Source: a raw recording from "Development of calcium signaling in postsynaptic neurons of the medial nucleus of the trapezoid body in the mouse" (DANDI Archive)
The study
The authors image calcium in neurons of the MNTB, an auditory brainstem relay driven by the calyx of Held, in slices from mice aged one day to three weeks. Transmitter receptor agonists or trains of electrical stimuli are given, to ask how receptor-mediated calcium signalling changes with age, across hearing onset at about day 12.

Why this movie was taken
It is one of many recordings, not chosen for what it shows. The slice is from a female mouse at postnatal day 14. DHPG, an agonist of group I metabotropic glutamate receptors, is applied in a run that also tests the blockers MPEP (mGluR5) and "LY" (exact compound not stated). Times, order and doses are not stored. Left: widefield GCaMP fluorescence (brighter when calcium rises), not corrected for bleaching. Right: change from the first 40 s, roughly corrected for bleaching; dark grey is none, black -7.7%, white +23.1%. Motion is uncorrected, so paired light and dark edges may be movement, slow darkening of cells bleaching, and bands or uniform shifts optical. 100 frames, about 12 s apart (one in 4 raw frames), 0 to 1190 s; brief events may be missed. Scale not recorded; no cells are labelled.

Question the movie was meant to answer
Does fluorescence change in MNTB cells during the DHPG and blocker run, and if so when, where and in which direction?

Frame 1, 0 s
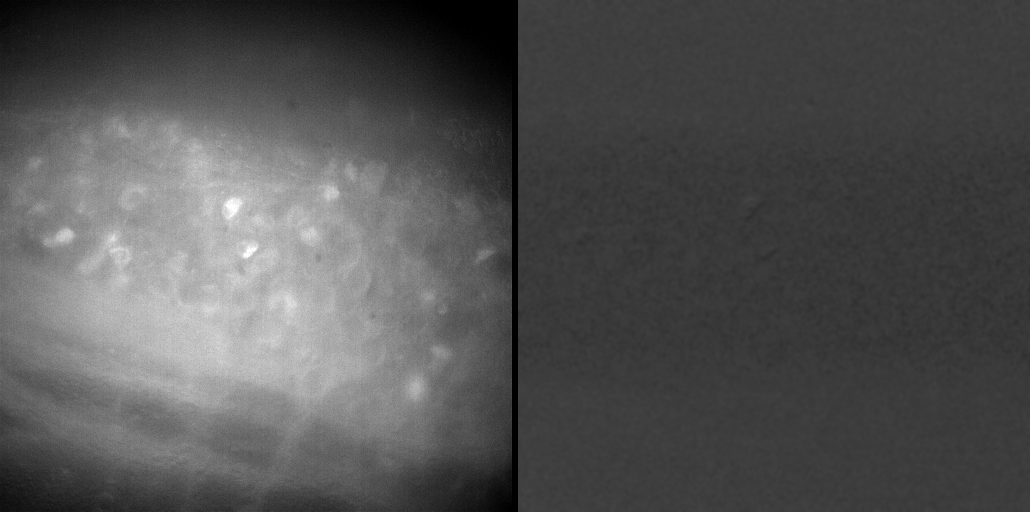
This slice holds part of the MNTB, where each rounded principal neuron normally receives one giant excitatory terminal, the calyx of Held, and turns its glutamate signal into precisely timed inhibition for sound localisation. Fast transmission runs through ionotropic receptors, with calcium entering mainly during spiking. DHPG bypasses the calyx and activates group I mGluRs (mGluR1 and mGluR5), which in other neurons couple through Gq and phospholipase C to IP3 and calcium release from the endoplasmic reticulum, often followed by entry across the membrane. MPEP should remove the mGluR5 share; "LY" may be an mGluR1 blocker, but that is a guess. At P14, just after hearing onset, the question is how much of this pathway remains.

The neurons are now at their starting level. Scattered somata stand out from a hazy neuropil, some as rings around a dimmer centre, as expected when GCaMP stays out of the nucleus. A few are solidly bright, which could mean high expression, raised resting calcium or poor health; brightness alone cannot separate these. The streaked, cell-poor tissue bordering them is probably fibre tract. The change map is nearly flat, but this frame belongs to its own baseline, so it says little about spontaneous activity.

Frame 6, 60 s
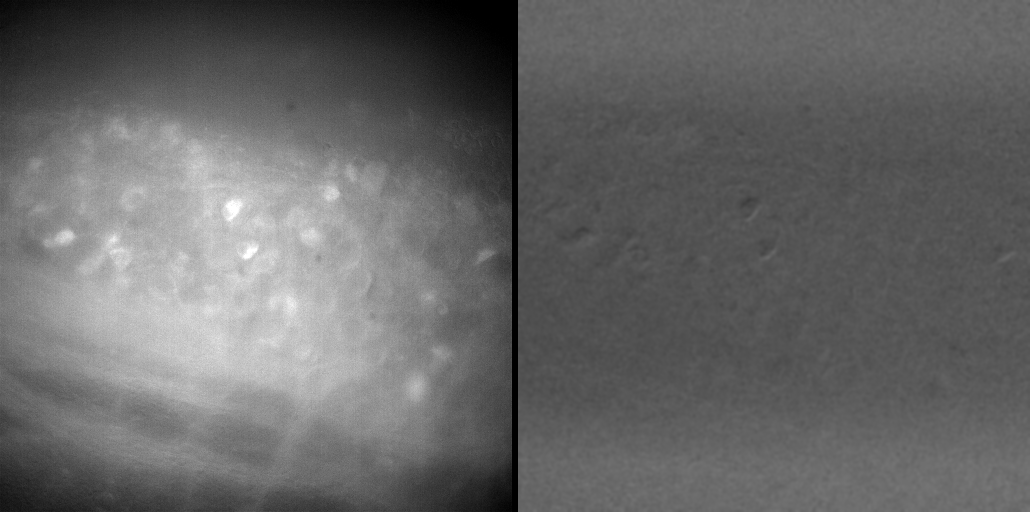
The MNTB neurons hold their calcium steady over this first minute. No soma brightens or dims as a whole against its neighbours, and the ring-shaped cells and the solidly bright ones keep their starting appearance. Known physiology fits this: slicing usually separates calyx axons from their cell bodies in the cochlear nucleus, so principal neurons have little input to make them spike. With samples 12 s apart, though, short transients could be missed.

The brightest somata develop paired dark and light edges that strengthen from about 36 s, all with a similar orientation, so the tissue is probably drifting slightly as solution flows past it. The few-percent rise at 60 s spans tract, neuropil and cells alike in broad bands, so it is optical rather than a calcium response. Either DHPG has not yet reached these cells, or its receptors are blocked or weakly coupled; without drug times, the quiet cannot distinguish these.

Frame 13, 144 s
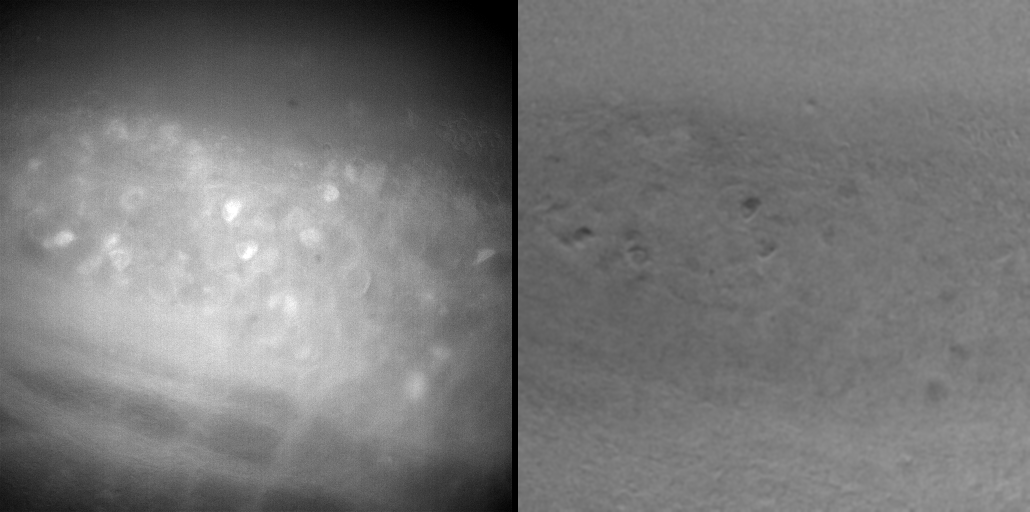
The MNTB neurons still show no calcium rise of their own, but from about 108–132 s the whole tissue begins to brighten. Fluorescence in the nucleus, flat since 60 s, climbs nearly 2% by 144 s before any bleaching correction, and margin and tract rise too. Two sister runs begin a similar tissue-wide rise within about half a minute of this time, so it may mark a solution change, perhaps DHPG arriving. No soma stands out within it, and it includes tissue with few somata, so an optical effect of the solution is likelier than neuronal activation; a diffuse neuropil or glial rise cannot be excluded.

Separately, a few of the brightest somata lose fluorescence relative to their surroundings. A bright soma near the tract is a faint dark disc by about 84 s and stays dark; the solidly bright cells deeper in the nucleus darken beneath their drift edges, and one ring-shaped neuron darkens along its rim. This slow, one-way course fits bleaching or a slow change of focus. A gradual fall from raised resting calcium could look similar, but store release would normally brighten somata.

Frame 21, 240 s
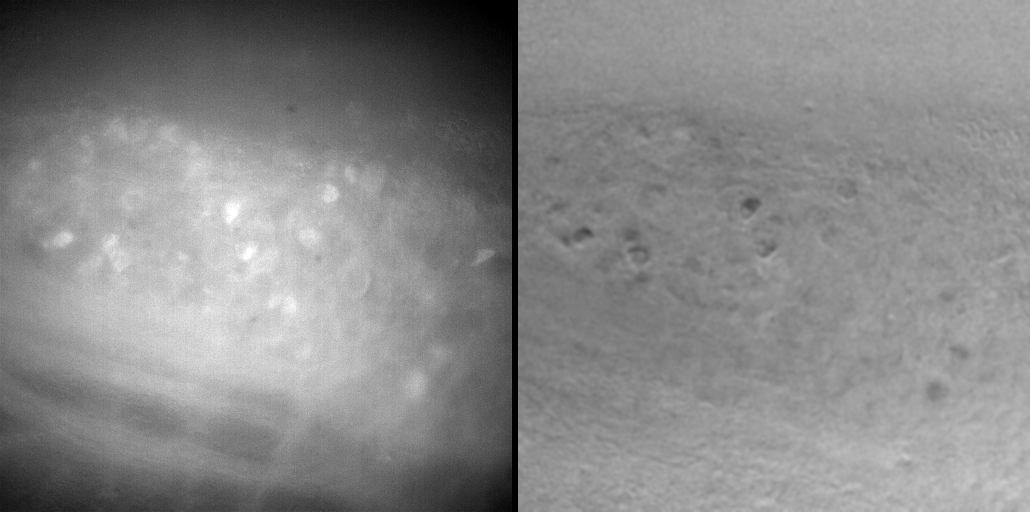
The MNTB neurons still show no DHPG-type calcium rise of their own four minutes in, although the tissue around them keeps brightening. Uncorrected fluorescence in the nucleus climbs until about 216 s, then levels off some 3% above its level at 100 s, so the lightening is not just the bleaching correction. Superimposed bands flip in the margins between samples; matched for these flips, the cell-poor margin rises about as much as the nucleus. With no soma singled out, a solution or light-path effect is likelier than an mGluR response, though a diffuse neuropil or glial rise is possible. In another P14 slice given DHPG alone, individual somata brightened against their surroundings from about 150 s, so such responses can be seen at this age.

Bright somata near the tract and deeper in the nucleus go on losing contrast, the tract-side one by about a fifth since 144 s, and fainter darkening reaches some ring-shaped cells along their rims. A few somata along the nucleus edge become slightly more distinct over the same time. Losses in some cells and gains in others suggest the slice is drifting in depth, with bleaching added; a fall in resting calcium need not be invoked.

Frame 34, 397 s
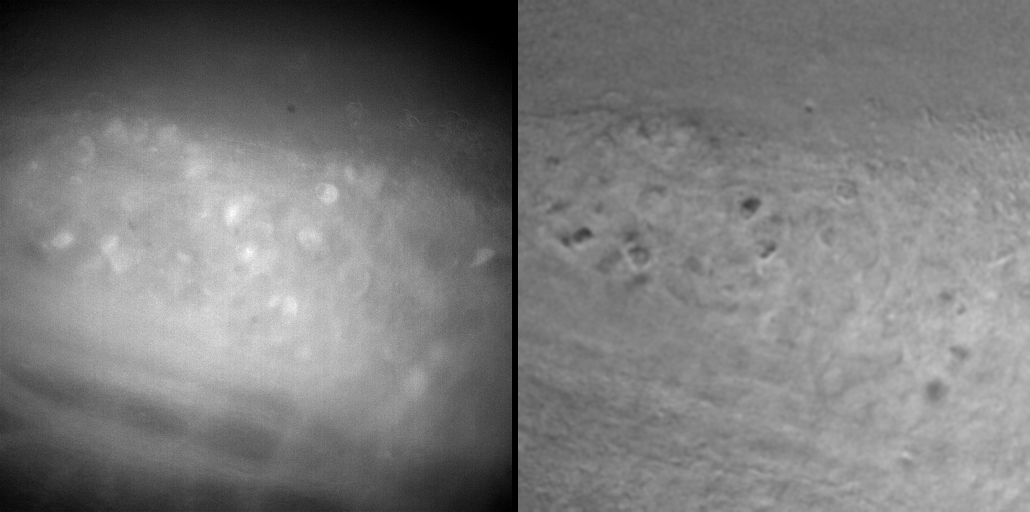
The MNTB neurons still show no DHPG-type calcium rise at 397 s. No soma brightens as a whole, and the cells that had darkened keep losing contrast with adjacent tissue: the soma near the tract stands out by about 4.5% instead of 6.5% at 240 s, and the solidly bright ones deeper in the nucleus fall more modestly. Meanwhile several somata along the nucleus edge become sharper and slightly brighter against their surroundings. Bleaching or falling calcium would not sharpen cells, so a slow shift in depth is carrying some out of focus and others in, with bleaching added.

The tissue-wide brightening ends. Uncorrected fluorescence in the nucleus holds until about 301–313 s, then declines by nearly 3% by 397 s. One sister run drops abruptly at about 300 s, which suggests a solution change, but here the turn is gentle and ordinary bleaching could produce it.

The nucleus looks lighter than the cell-poor tissue above it at 397 s because that tissue flips between two levels about 4% apart, high at 373 s and low at 385–397 s. The tract side flips with it, so this is optical and no neuropil response.

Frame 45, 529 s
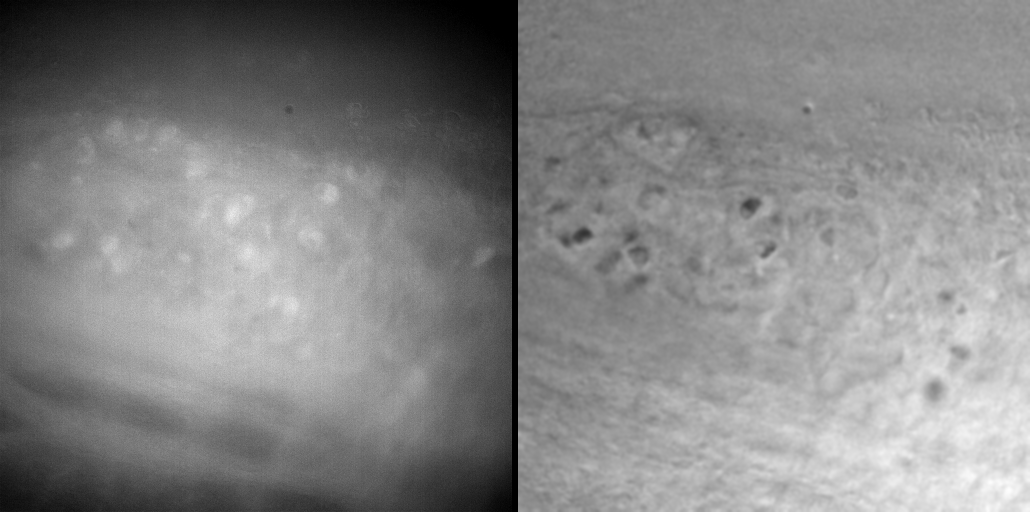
The MNTB neurons still show no DHPG-type calcium rise through 529 s, and no soma brightens abruptly. The soma near the tract loses about a third of its remaining contrast over this interval, and the solidly bright cells deeper in the nucleus also fade toward the haze, without a step. By 529 s their outlines are soft, while somata along the nucleus edge and a thin bright process beside a deep cell are clearer than at the start. The slice has therefore moved in depth, so much of the somatic loss is defocus on top of GCaMP bleaching, and it is weak evidence about calcium.

The contrast between nucleus and cell-poor tissue seen at 397 s is gone by 409 s, returns at 445–457 s, then goes again, as the margins flip between two levels. The tract flips with them, and the corrected map becomes palest toward the dim margin. Uneven illumination or bleaching explains that better than mGluR signalling. Uncorrected fluorescence in the nucleus simply declines, by under 2%. Whether DHPG is now absent, blocked or ineffective remains open.

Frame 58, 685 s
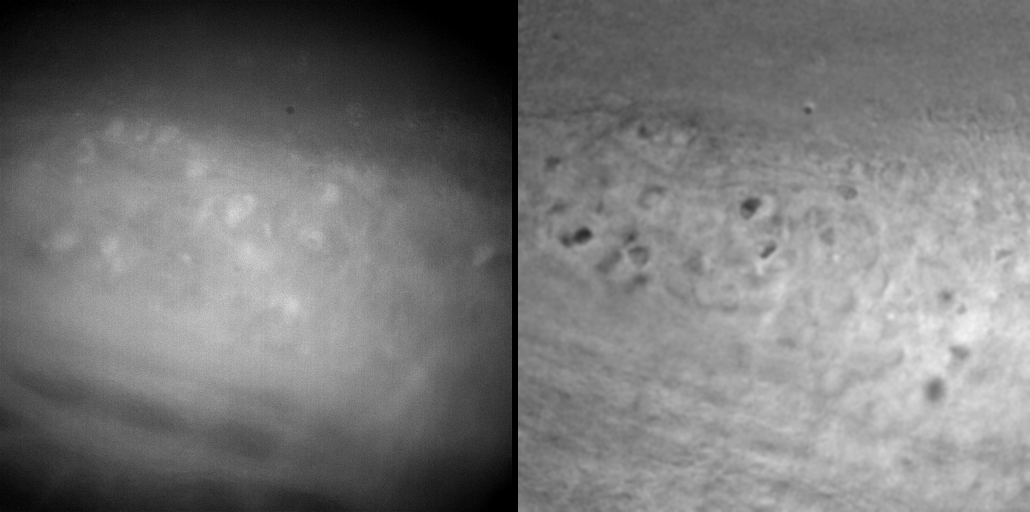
The MNTB neurons still show no DHPG-type calcium rise through 685 s. No soma brightens abruptly; the soma near the tract has nearly merged with the haze, standing out by under 2% where it stood out by about 3% at 529 s, and the deeper bright cells fade less steeply. One solidly bright cell near the middle of the nucleus now looks more like a ring. Bleaching plus a shift in depth, which brings a different part of that cell into focus, would explain this without any change in calcium.

The cell-poor margins on both sides of the nucleus flip together between two levels, low at 565–577, 601, 649 and 685 s and high in between. Synchrony across such different tissue, with single-sample switches, points to illumination or camera readout.

One diffuse patch among the dark tract-side somata keeps growing paler across these flips. At the start it was a dim gap, about 5% darker than its surroundings; now it is about 2% darker. Haze filling the gap as its neighbours blur explains this more simply than a neuropil calcium rise.

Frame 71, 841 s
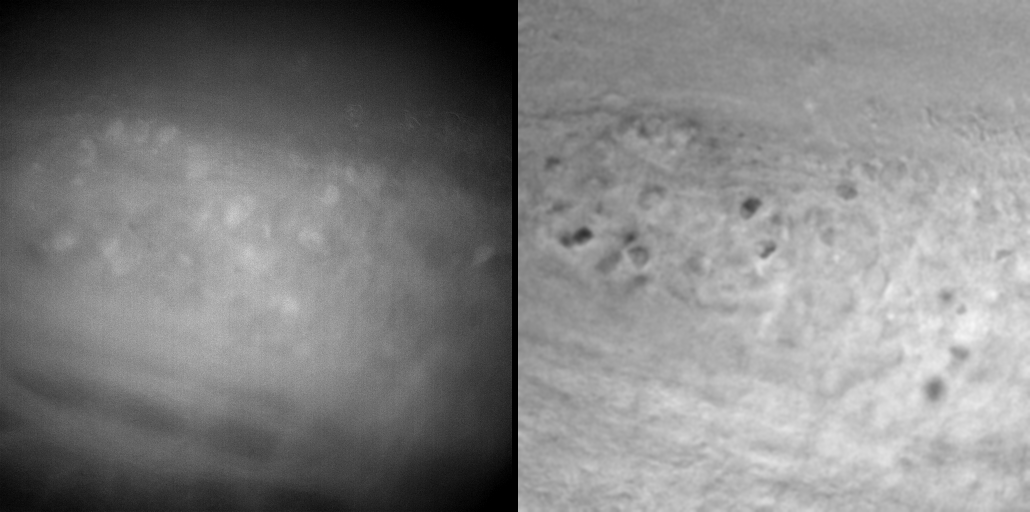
The MNTB neurons still show no DHPG-type calcium rise of their own through 841 s, but the whole tissue brightens in a small step at 733–745 s. Fluorescence in the nucleus, which had been falling steadily, gains about 1% before any correction and then resumes its fall; cell-poor margin and fibre tract step up with it. A similar but larger tissue-wide rise starts at 733–769 s in two sister runs, so it probably follows the protocol, perhaps a second drug exchange. The slice also shifts sideways abruptly between about 650 and 721 s and a speck over the margin disappears, as flow might cause. Since tissue with few somata brightens as much and no soma stands out, an optical effect of the exchange is likelier than mGluR signalling, though a weak diffuse response cannot be ruled out.

The somata near the tract and deeper in the nucleus now keep nearly the same contrast, so their long loss has slowed. One soma near the cell-poor edge goes on darkening gradually, by focus change or bleaching more simply than by a calcium fall confined to one cell.

The diffuse patch among the tract-side somata stands out no more than before.

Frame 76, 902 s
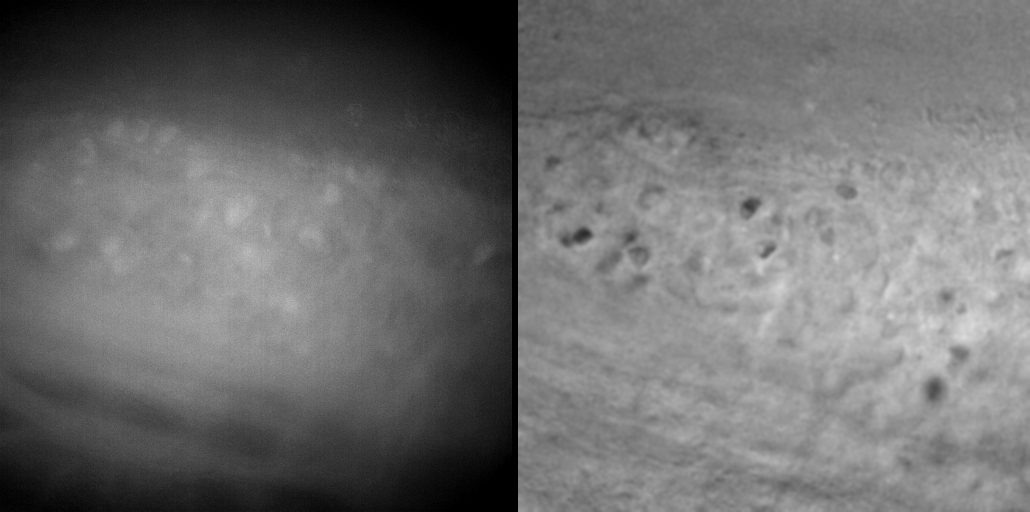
The MNTB neurons still show no DHPG-type calcium rise through 902 s. The dark somata near the tract and deeper in the nucleus keep their outlines and nearly the same contrast with adjacent tissue, so neither recovery nor a new fall in somatic calcium is evident. The tract-side soma looks slightly darker at 902 s, but the tissue around it has darkened too, which gives no reason to infer a change within that cell.

The fibre tract and cell-poor margins darken by 853–865 s, partly recover by 877–889 s and darken again at 902 s. The nucleus does not share that recovery: it falls steadily, by nearly 3% before correction since 841 s, and most on its tract side. The gain made at 733–745 s is thus being lost. Bleaching or dimming light explains a fall that spreads across cells, neuropil and tract; a fading neuropil response would be hard to separate from it. Because somata stay distinct through these swings, a strong, sustained response confined to them should be detectable; a weak neuropil signal or brief release from stores could still be missed.

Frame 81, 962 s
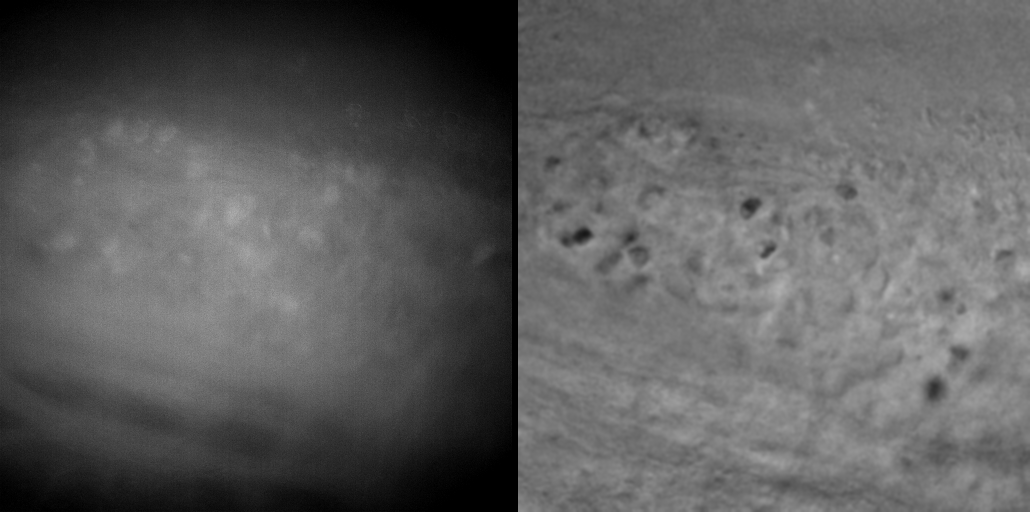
The MNTB neurons still show no DHPG-type calcium rise through 962 s, but the tissue around them loses signal faster. The dark somata near the tract and deeper in the nucleus keep their outlines and much the same contrast with adjacent tissue. They look darker only because their surroundings fall too, so a selective drop in somatic calcium is not evident.

The fall steepens from 914 s, across the neuropil and into the fibre tract, and takes nearly 5% of uncorrected fluorescence from the nucleus by 962 s. It is strongest toward the tract side. Two sister runs drop by several percent within one sample at the same 914 s, so a solution change ending a drug exchange may contribute here too. Those drops spread through cells, neuropil and margin alike, which looks optical, and the slower fall here also fits dimming light or bleaching. A neuropil response ending on washout remains possible but unsupported, since no soma takes part.

The cell-poor margin lightens at 926 s and then alternates. The pale patch among the tract-side somata falls with its surroundings and keeps its contrast, as a dim gap filled by haze would.

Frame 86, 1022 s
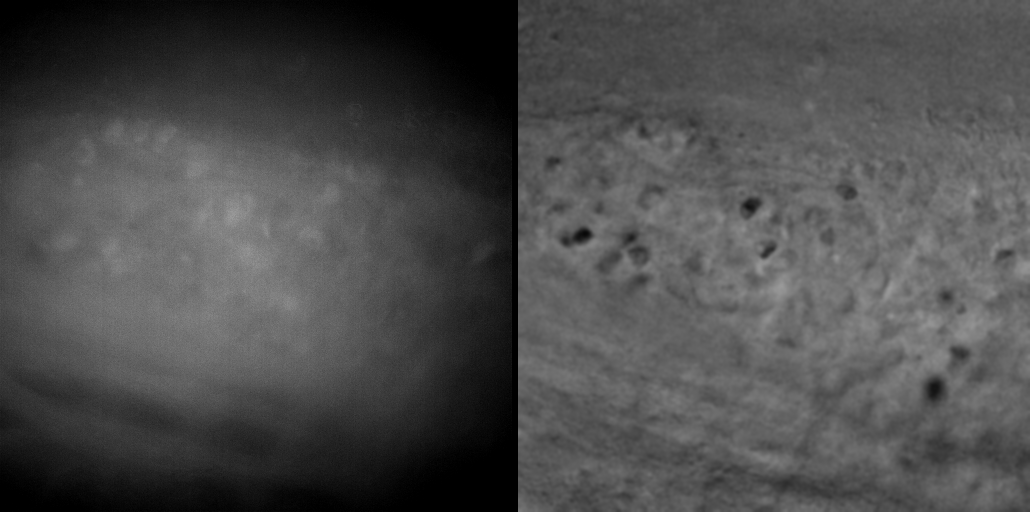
The MNTB neurons still show no DHPG-type calcium rise through 1022 s, and the general loss of signal now takes in the whole slice. The dark somata near the tract and deeper in the nucleus keep their outlines and nearly all their contrast with adjacent tissue. They look blacker only because everything around them falls too, so neither calcium release nor a selective drop in somatic calcium is evident.

The cell-poor margins lighten briefly at 974 s, then darken sharply by 998 s, while the nucleus falls more gradually and all regions are darker by 1022 s. Uncorrected fluorescence in the nucleus is now about 14% below its starting level, yet the corrected map is still slightly above baseline, because the correction assumes steady fading and this slice fades late. A loss shared by tract, margin and nucleus fits dimming illumination or accelerating bleaching better than neurons lowering their calcium after drug washout.

The light patch among the tract-side somata stays paler than its surroundings as both darken. Its persistence without an onset suggests uneven bleaching or haze rather than an mGluR response.

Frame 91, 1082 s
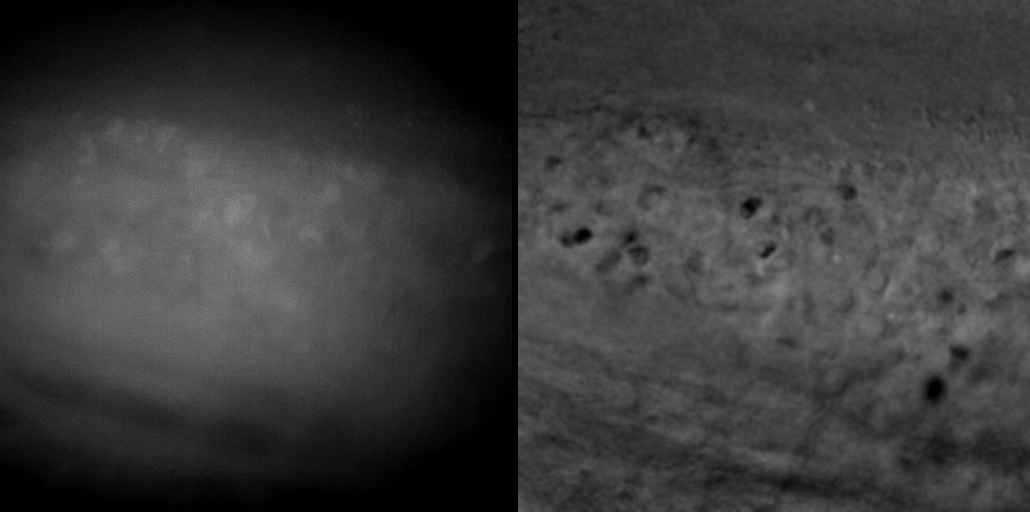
The MNTB neurons still show no DHPG-type calcium rise through 1082 s. The dark somata near the tract and deeper in the nucleus keep their outlines and their contrast with adjacent tissue, so neither release from stores nor a selective fall in somatic calcium is evident. The two somata near the cell-poor edge and at the lateral limit of the view still lose a little contrast, gradually, as bleaching or a continuing focus change would cause.

The fibre tract and cell-poor margins brighten at 1034 s and fall back by 1046 s, with a slight recovery at 1070 s, while the nucleus keeps falling through the flash. That rules out somatic calcium as its source and fits the light or readout fluctuations seen throughout. All regions are darker at 1082 s than at 1022 s, the tract and margins by only slightly more than the nucleus, so the balance between nucleus and margin hardly changes. Nothing here marks the start or end of a drug response, and a weak neuropil signal would be hidden beneath the shared fall.

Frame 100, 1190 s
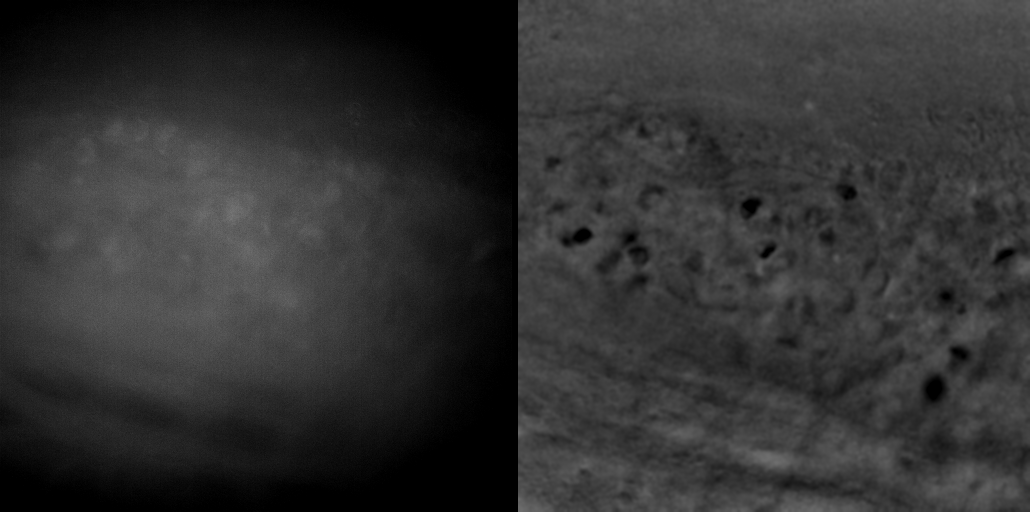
The MNTB neurons end the recording without a visible DHPG-type calcium rise of their own. No soma brightens as a whole, and the same dark cells, near the tract and deeper in the nucleus, keep their places and outlines. They look blacker mainly because the neuropil around them falls too; the somata near the cell-poor edge and at the lateral limit also lose further contrast. The darkest are near the bottom of the display range, so a small additional loss in them would be hard to judge.

The cell-poor margin lightens at 1106 s, dips at 1118 s and recovers at 1130 s, while the nucleus falls almost without pause to its lowest level by 1178–1190 s. Margin and nucleus then both sit near the map's zero. The correction forces that, being anchored to these last samples, so it does not mean that calcium has returned to baseline. Uncorrected fluorescence is about 22% below its start in the nucleus and less reduced in the upper margin, as bleaching or dimming light would leave it; a slow shared fall in resting calcium remains possible.

Over the whole run, no sustained somatic response was evident. Without drug times, that cannot separate effective block from weak mGluR coupling at P14, and brief or weak signals could have been missed.

